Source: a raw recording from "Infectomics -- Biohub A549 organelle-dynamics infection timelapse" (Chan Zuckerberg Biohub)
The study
Live human lung adenocarcinoma cells (A549) carrying a fluorescent organelle reporter and a viral-infection sensor are filmed by light-sheet fluorescence and label-free microscopy, with or without flavivirus. With this marker, six uninfected fields (A1) and six Zika virus fields (MOI 5, A2) were filmed.

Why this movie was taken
It is one uninfected control field (no virus or vehicle added), for comparison with the Zika fields; it was not chosen for what it shows. Top: green = SEC61B (endoplasmic reticulum), magenta = mCherry infection sensor. From general knowledge, not the record, such sensors are anchored in the ER and move into the nucleus once cut by viral protease. Bottom: label-free phase of the same field, one plane. 66 frames, 30 min apart, from 3.5 to 36 h after the other wells were infected (taking the archive's time as the first frame); 0.186 µm per pixel. Fluorescence is a projection that may not span the whole cell depth, shown with gamma 0.7 and fixed contrast; the brightest parts can saturate. Bleaching, drift and focus are uncorrected. Fields of one well can overlap, so they are not independent replicates.

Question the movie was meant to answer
Without virus, how do the ER marker, the sensor's distribution, and cell shape and number behave over this period?

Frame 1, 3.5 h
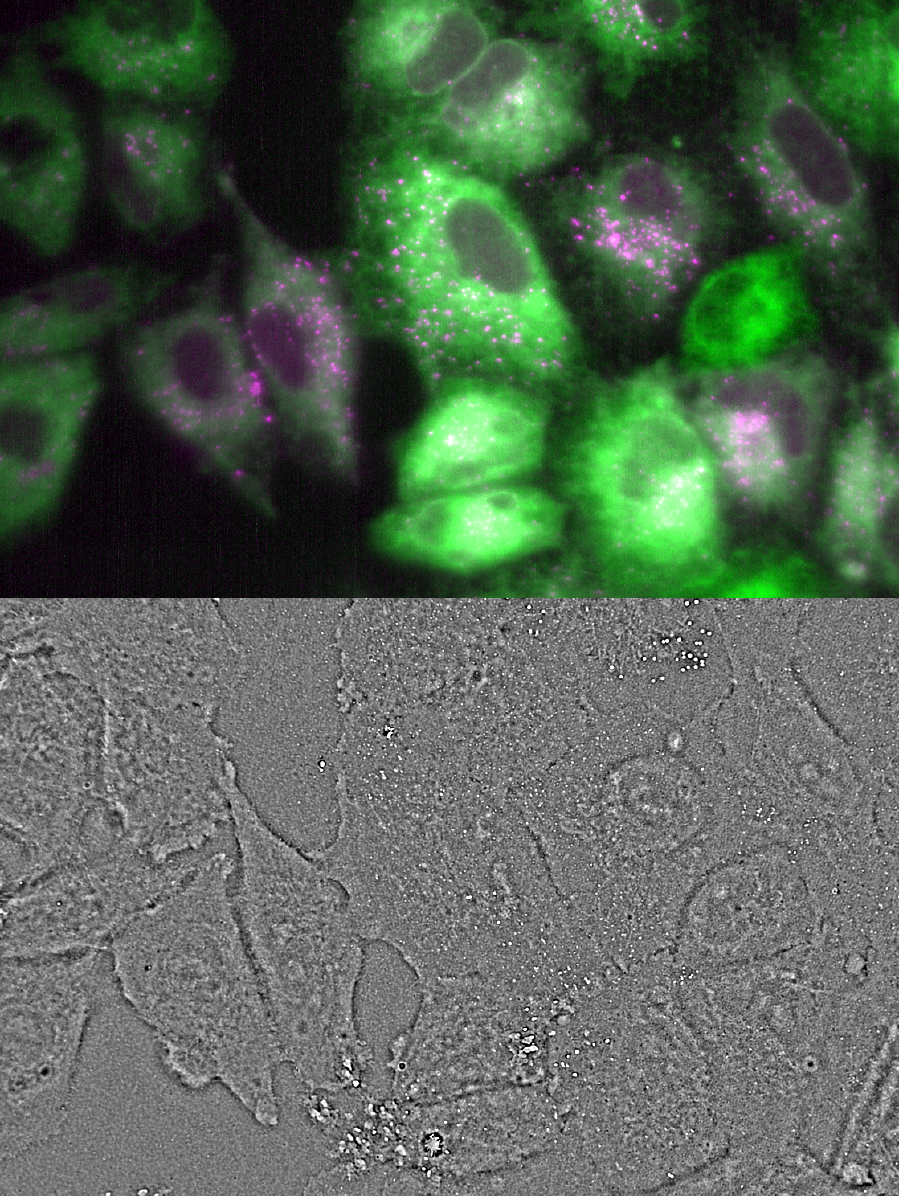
These A549 cells are lung-derived epithelial tumour cells growing as a loose, motile sheet. SEC61B belongs to the translocon, the channel that feeds new secretory and membrane proteins into the endoplasmic reticulum, so its reporter outlines an ER continuous with the nuclear envelope. Flaviviruses are known to rebuild this membrane into replication sites, and their protease should release the sensor's mCherry into the nucleus. Without virus, this field tests how much ER, sensor and cell number change through growth, division and imaging alone.

At the start the cells look healthy. They lie flat and spread, with thin edges bordering open substrate, so there is room to migrate and divide. The ER fills the cytoplasm, is densest beside the nucleus and leaves the nucleus dim, with an envelope rim on two adjacent nuclei. SEC61B level differs greatly between neighbours, probably reflecting uneven reporter expression and cell thickness.

The sensor is mostly in cytoplasmic puncta, scattered or clustered beside the nucleus, rather than in an even ER pattern. These are probably lysosomes, where mCherry resists degradation, though sensor aggregates are possible. Some nuclei carry a faint haze, perhaps out-of-focus cytoplasm or a little free mCherry, so weak nuclear signal alone cannot indicate infection.

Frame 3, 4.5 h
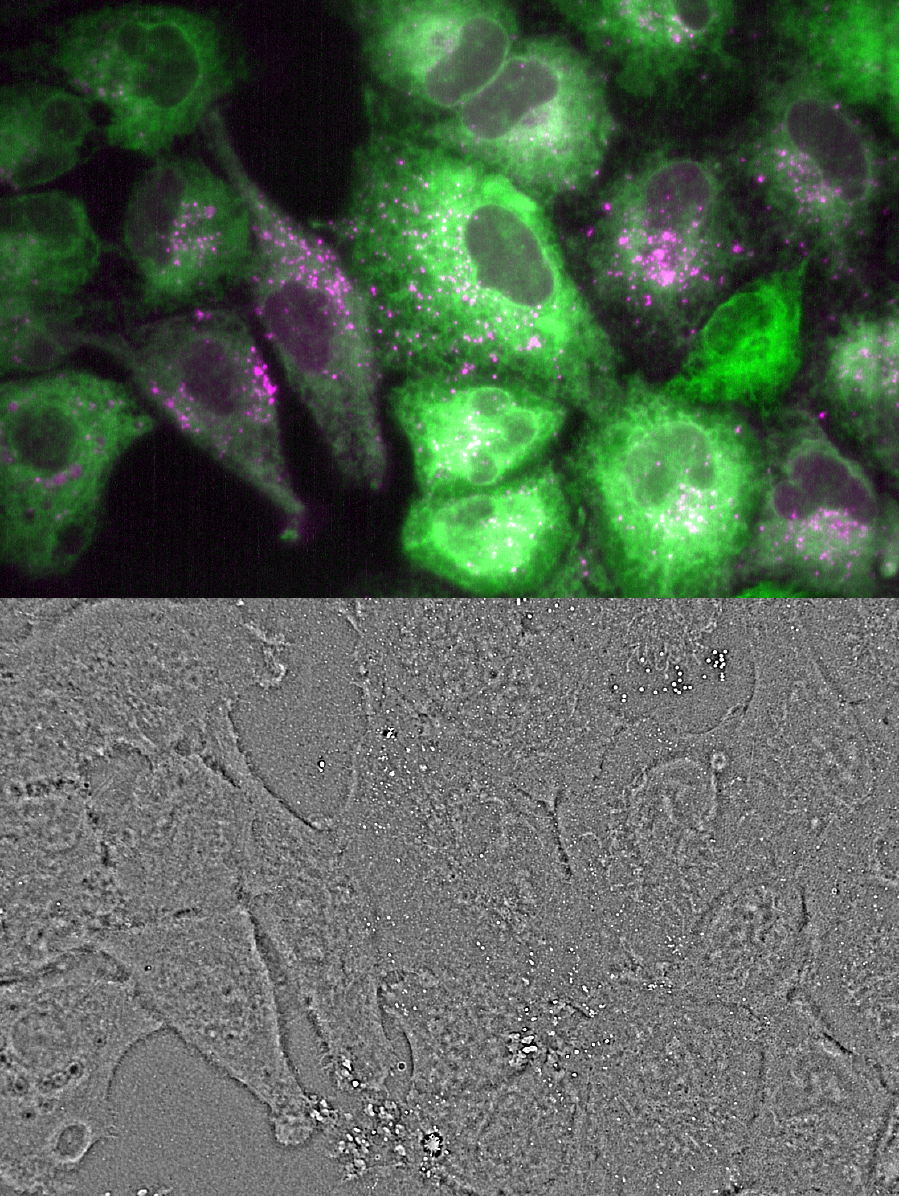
The sheet is remodelling through migration, with no visible division or death. Between the two slender cells at the open substrate, the contact opens from one end into a gap as the left cell draws out a narrow tail, probably because its adhesions there release slowly. The cell at the gap's left border advances several micrometres into the free space. The small cell with abundant SEC61B changes from oval to angular with pointed processes, and its ER stretches with it, as expected when ER tubules follow microtubules.

ER network and envelope rims now stand out in most cells, largely through better focus, so this is not evidence of ER expansion. It does reveal lobed nuclei, common in tumour lines, with sensor puncta gathered beside them.

Those puncta rearrange within the hour, consistent with motile lysosome-like organelles, but stay cytoplasmic, with no clear nuclear gain. The small SEC61B-rich cell has almost none, so sensor expression probably varies independently of the ER reporter.

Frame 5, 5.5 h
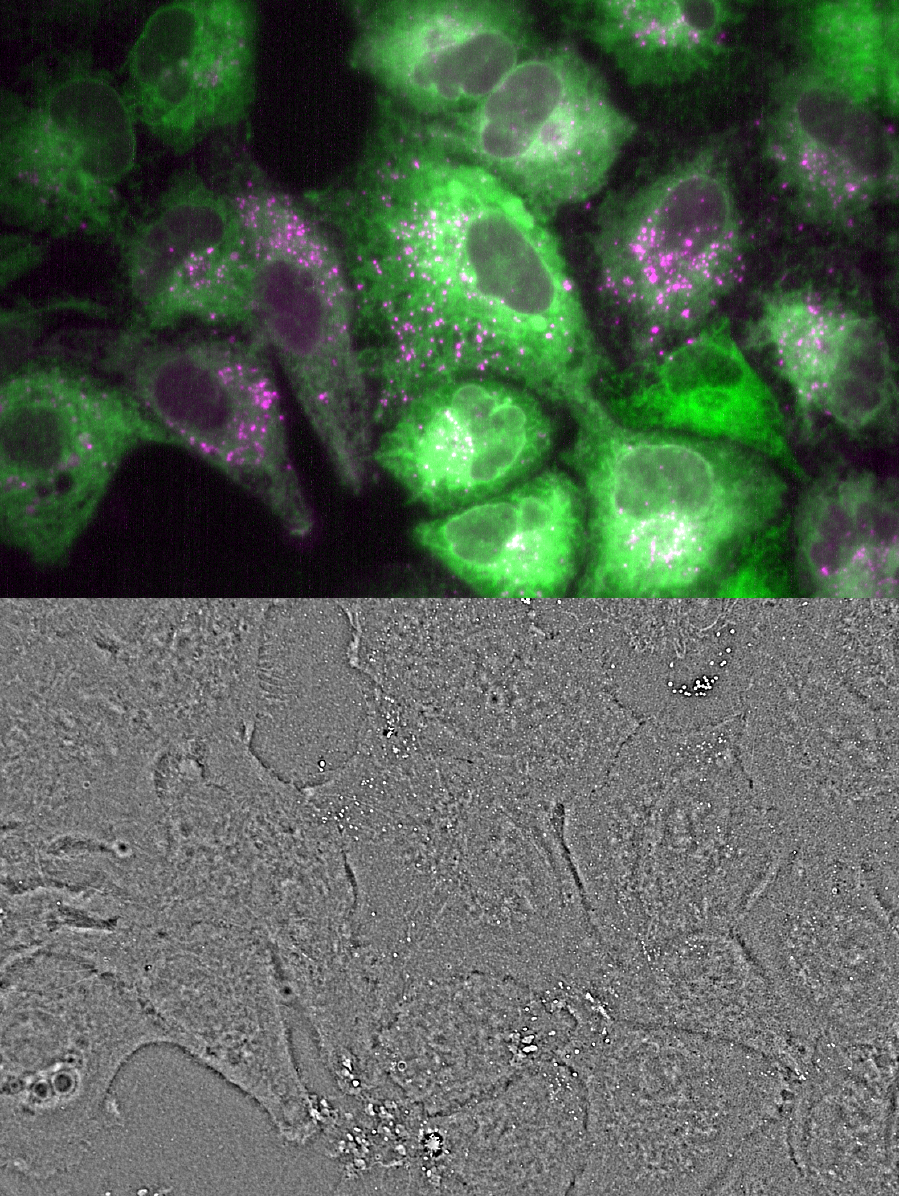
The cells keep migrating, and the sheet loosens and rearranges without visible division or death. The upper slender cell keeps its long upper tail until 5.0 h, then pulls it in within half an hour, the abrupt recoil expected when rear adhesions finally release. Its lower neighbour's nucleus shifts a few micrometres away while the tail tip stays put, so that end probably remains anchored. The small SEC61B-rich cell becomes triangular and extends a process between its neighbours, carrying ER into it.

Sensor puncta remain cytoplasmic but rearrange differently in neighbouring cells: a compact cluster spreads out in one, while those beneath another's nucleus gather tightly. This suits lysosomes moving both ways on microtubules better than fixed aggregates. No nucleus clearly gains sensor.

In the cell at the lower-left gap, two round bodies in phase match holes in the ER, probably fluid-filled vacuoles such as macropinosomes. Vacuoles alone therefore cannot indicate infection.

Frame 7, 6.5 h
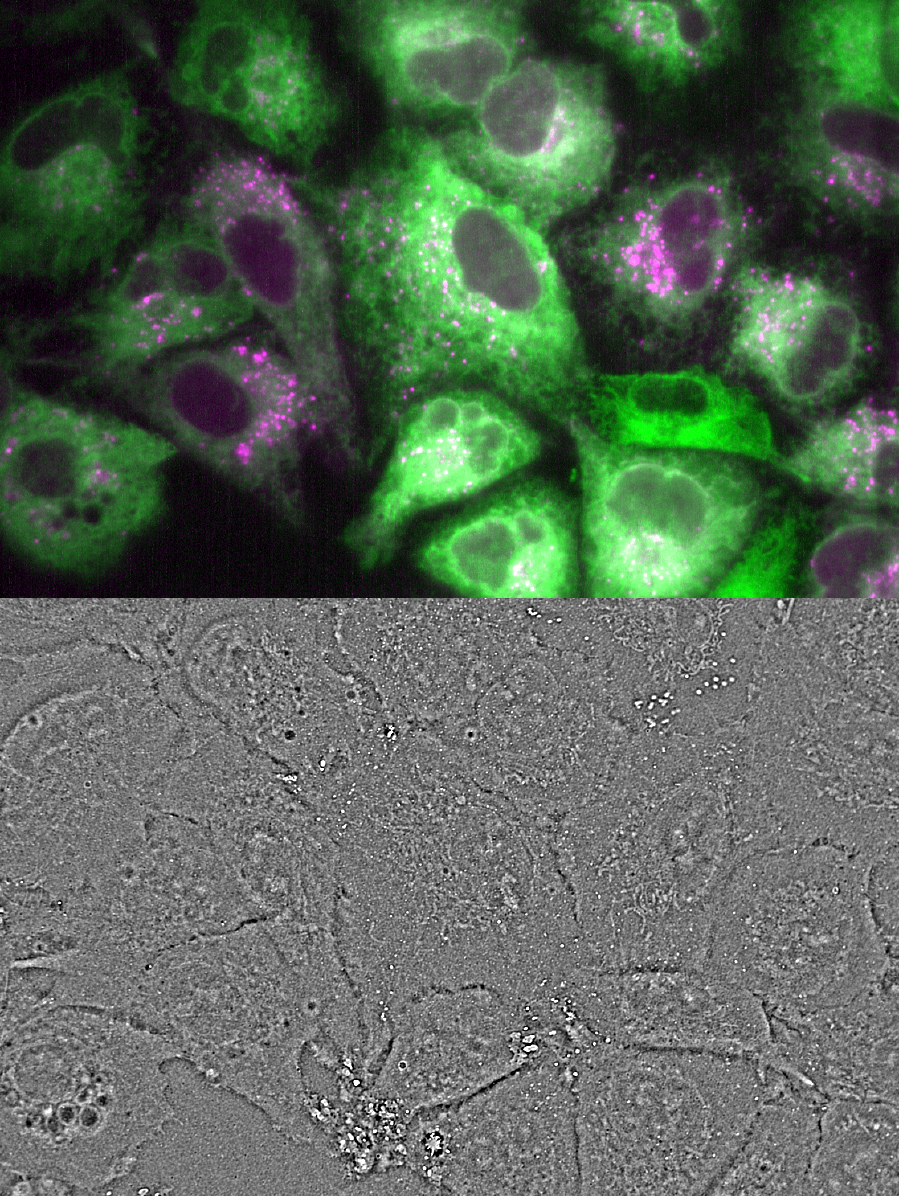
Migration is now closing open space, with no visible division or death. The upper-left cell advances steadily into the free substrate beside it, and by 6.5 h its body and ER fill most of the gap. The lobed-nucleus cell below the large central cell is rounded until 6.0 h, then sends out an ER-filled process within half an hour. A cell with abundant puncta enters from the right edge, so cell number here can change without division.

The upper-left nucleus goes from oval to kidney-shaped, with ER gathered in its hollow. In the upper-right cell, sensor puncta gather beside a nucleus that now looks notched. Microtubule-based forces around the centrosome could explain both, though nuclear rotation might expose an existing notch. Several nuclei look richer in sensor, but mainly because overlying ER signal has faded, so this does not show sensor release.

The lower-left cell's vacuoles increase from two to about five, supporting ongoing fluid uptake or vacuole swelling without virus.

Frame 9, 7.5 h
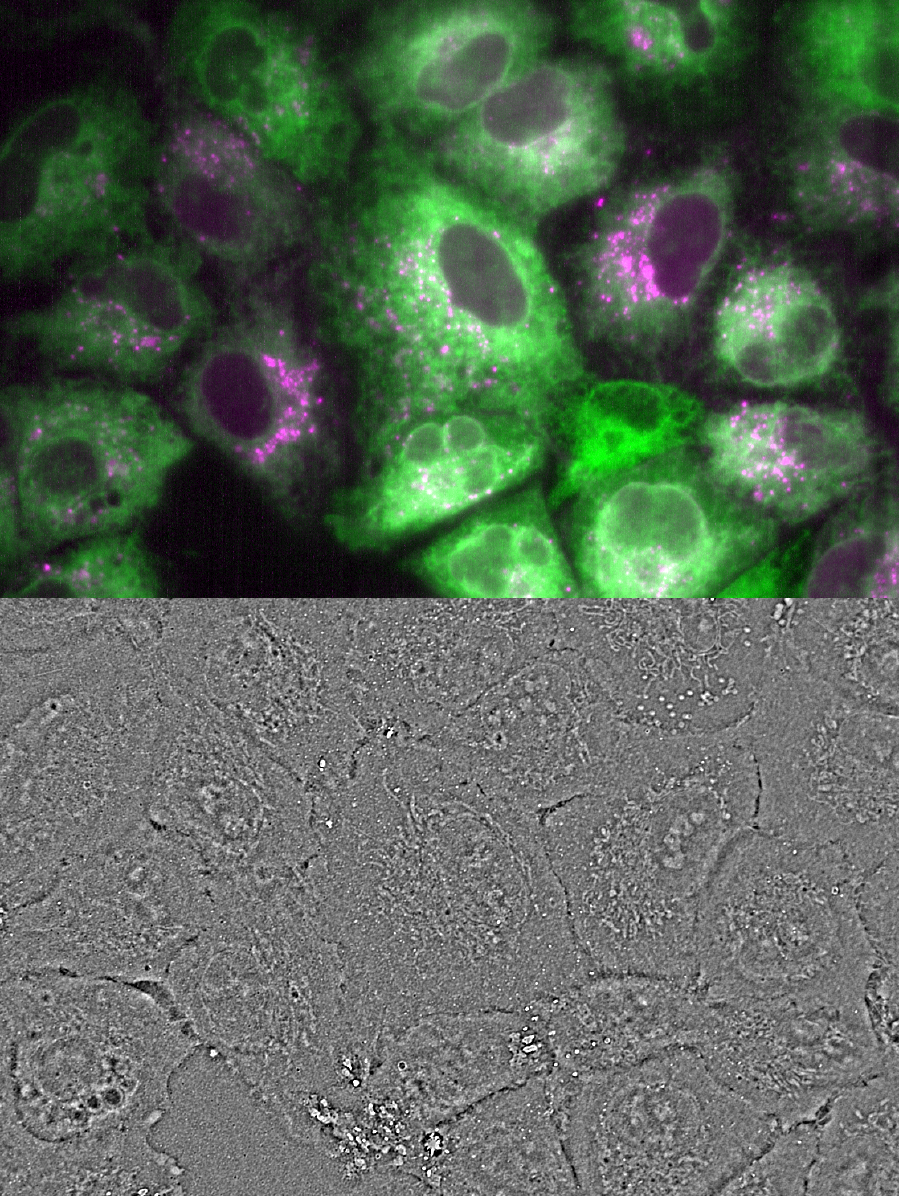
The cells keep trading places by extending one end and retracting the other, with no visible division or death. The small SEC61B-rich cell reverses its polarity: it draws in its right-hand process by 7.0 h, then by 7.5 h becomes compact and pushes an ER-filled process down between its neighbours on the opposite side. The puncta-rich cell that came from the right edge moves into the vacated space. The upper slender cell keeps its long lower tail until 7.0 h and loses it by 7.5 h, again suggesting sudden adhesion release.

The upper-right nucleus largely loses its notch, and the nucleus below the SEC61B-rich cell rounds out. Some nuclear indentations are therefore reversible or depend on viewing angle, although deeply lobed nuclei persist.

The upper-right nucleus shows a slightly clearer sensor haze, but its puncta stay cytoplasmic, so thinner overlying ER or focus is likelier than release. The lower-left cell's vacuoles look smaller and more dispersed around the nucleus, suggesting turnover rather than progressive damage.

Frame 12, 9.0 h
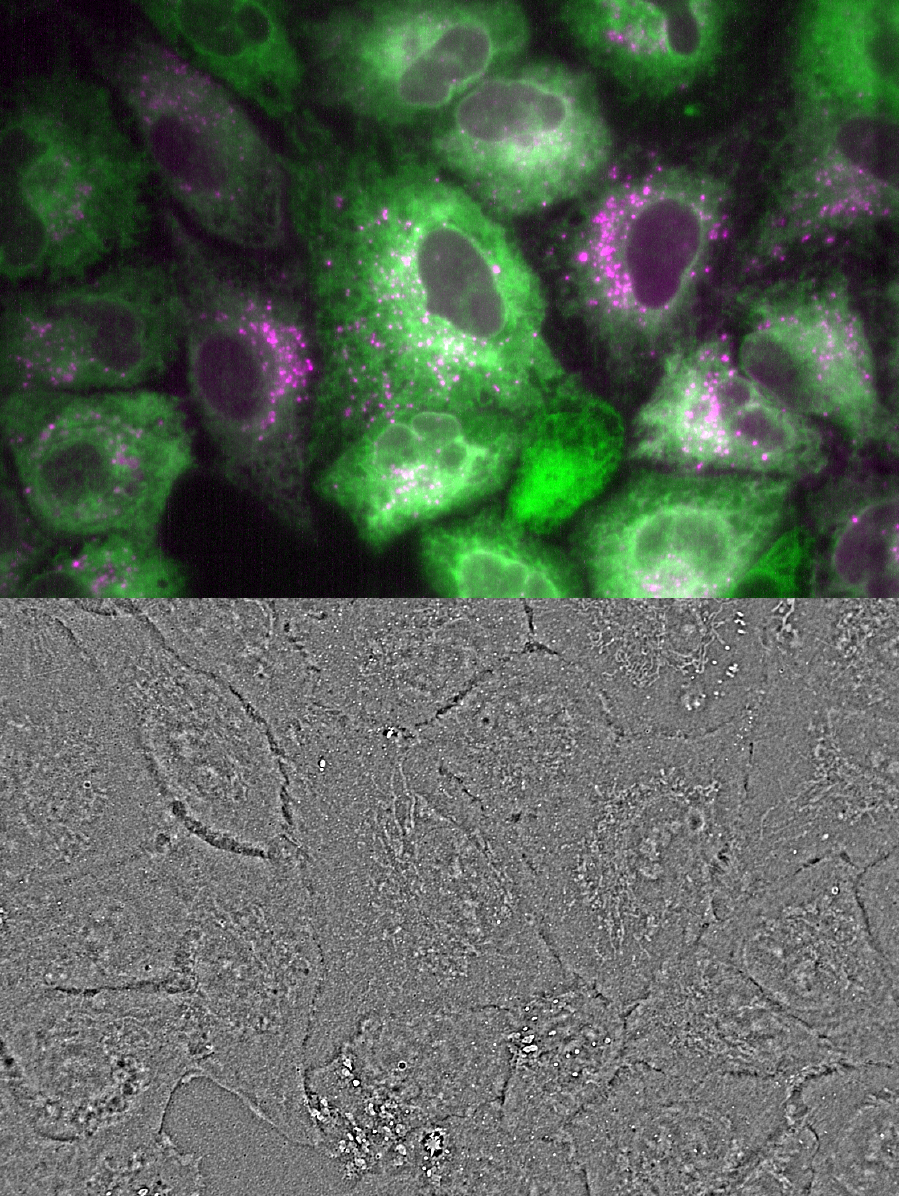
The cells keep exchanging neighbours by crawling, with no visible division or death. The small SEC61B-rich cell withdraws its right-hand side and becomes compact, its densest ER settling below the nucleus. Its nucleus stays faintly outlined, so this looks like migratory contraction rather than mitotic rounding. The puncta-rich cell from the right broadens into the space, its front advancing about 10 µm, fastest before 8.0 h. The upper slender cell shifts up and draws into a spindle, while the lower one extends a tail along the open substrate. A cell at the top edge partly leaves view.

In the puncta-rich cell, the sensor bunches beside the nucleus at 8.0 h, then spreads again, supporting two-way organelle transport. No nucleus clearly gains sensor.

The large central nucleus and one of the upper pair become indented, so nuclear shape or orientation changes without virus. The lower-left cell's largest vacuoles disappear, leaving smaller ones, which strengthens the case for turnover.

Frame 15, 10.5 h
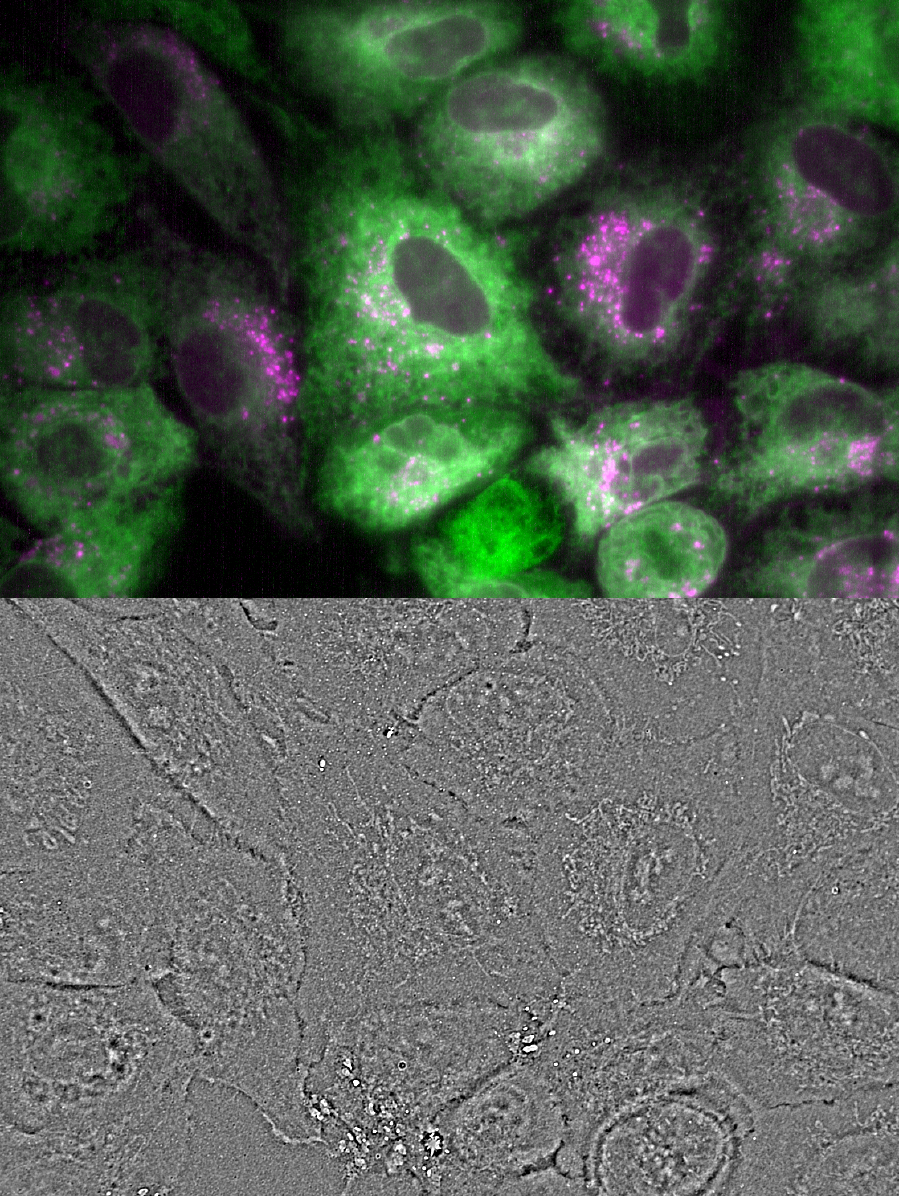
One cell is probably entering mitosis, the first division-like change here. The cell at the bottom, below the puncta-rich cell that came from the right edge, is still spread with a clear envelope rim at 9.0 h. By 9.5 h its nuclear outline is hazy, by 10.0 h its margins have drawn in, and by 10.5 h it is round and thick-edged in phase. Its ER is now layered around an irregular, dim centre with no clear envelope, as expected when the envelope breaks down and ER is excluded from the spindle. Cortical actomyosin tension and adhesion loss usually drive such rounding. Chromosomes are unlabelled, so division must confirm it. Its sensor puncta stay outside the centre.

Nearby, the right-hand cell extends an ER-filled process by 9.5 h, withdraws it by 10.0 h, then spreads away from the cell that came from the right edge, whose nucleus is lobed, opening a gap. The small SEC61B-rich cell crawls steadily down and left. A different puncta-rich cell, the upper-right one beside the large central cell, develops a notched nucleus from 10.0 h, without clear sensor gain.

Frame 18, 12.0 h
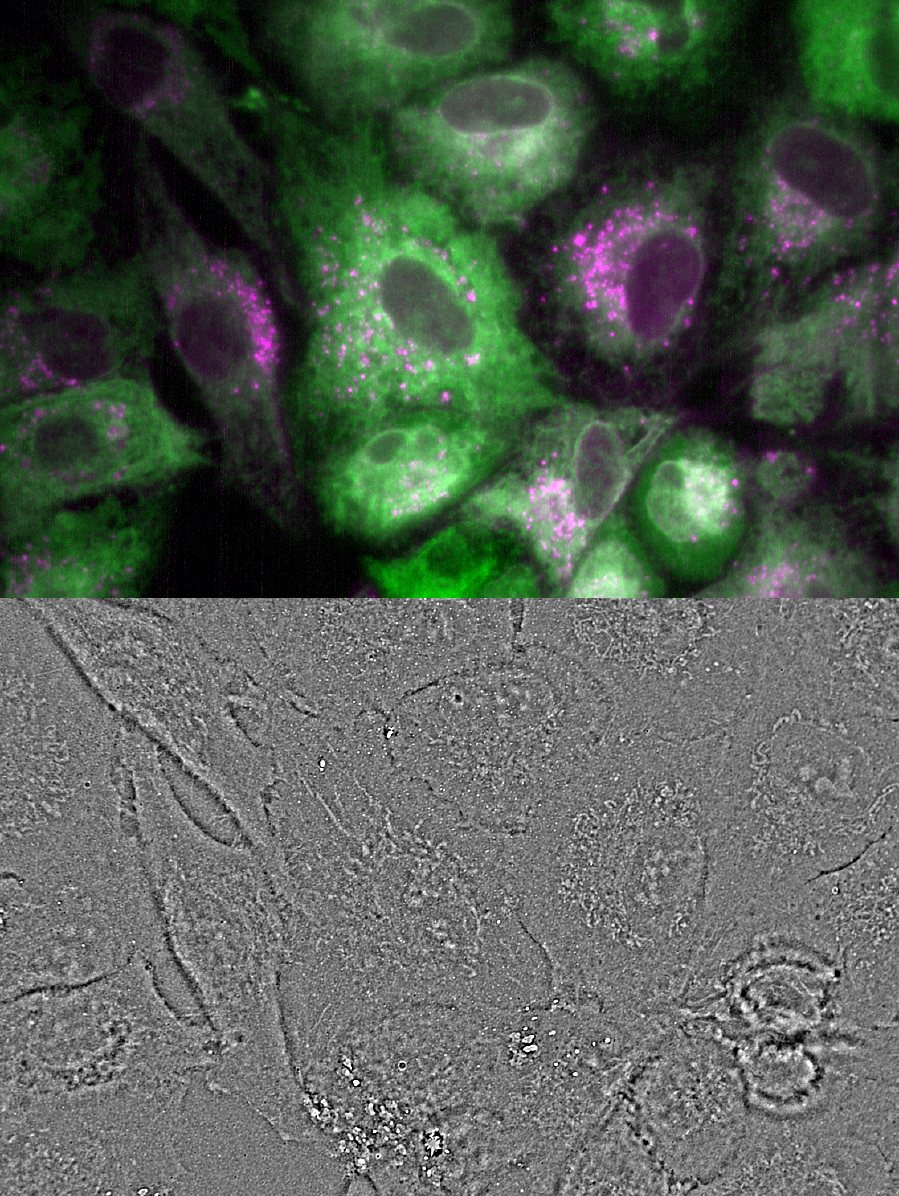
The bottom cell completes mitosis, confirming the division suspected at 10.5 h. By 11.0 h two smaller cells replace it, both carrying sensor puncta, so these organelles pass to both daughters. The right daughter shows a clear nuclear rim by 11.5 h, with dense ER beside it, as ER membranes enclose the chromosomes and the cytoplasm reorganises. That ER looks richer partly because the cell is still thick, so this is not ER expansion.

The right-hand cell probably follows. Its nucleus is intact at 11.0 h, but by 11.5 h its margins contract and layered ER surrounds an irregular centre. By 12.0 h phase shows two thick-edged bodies, probably daughters in cytokinesis. They give little SEC61B signal, perhaps because they rise beyond the projected depth; fragmentation in death is less likely, and respreading would settle it.

The puncta-rich nucleus loses its notch by 11.5 h without clear sensor gain, another reversible indentation. Lens-shaped gaps open around the lower slender cell as it narrows into a spindle.

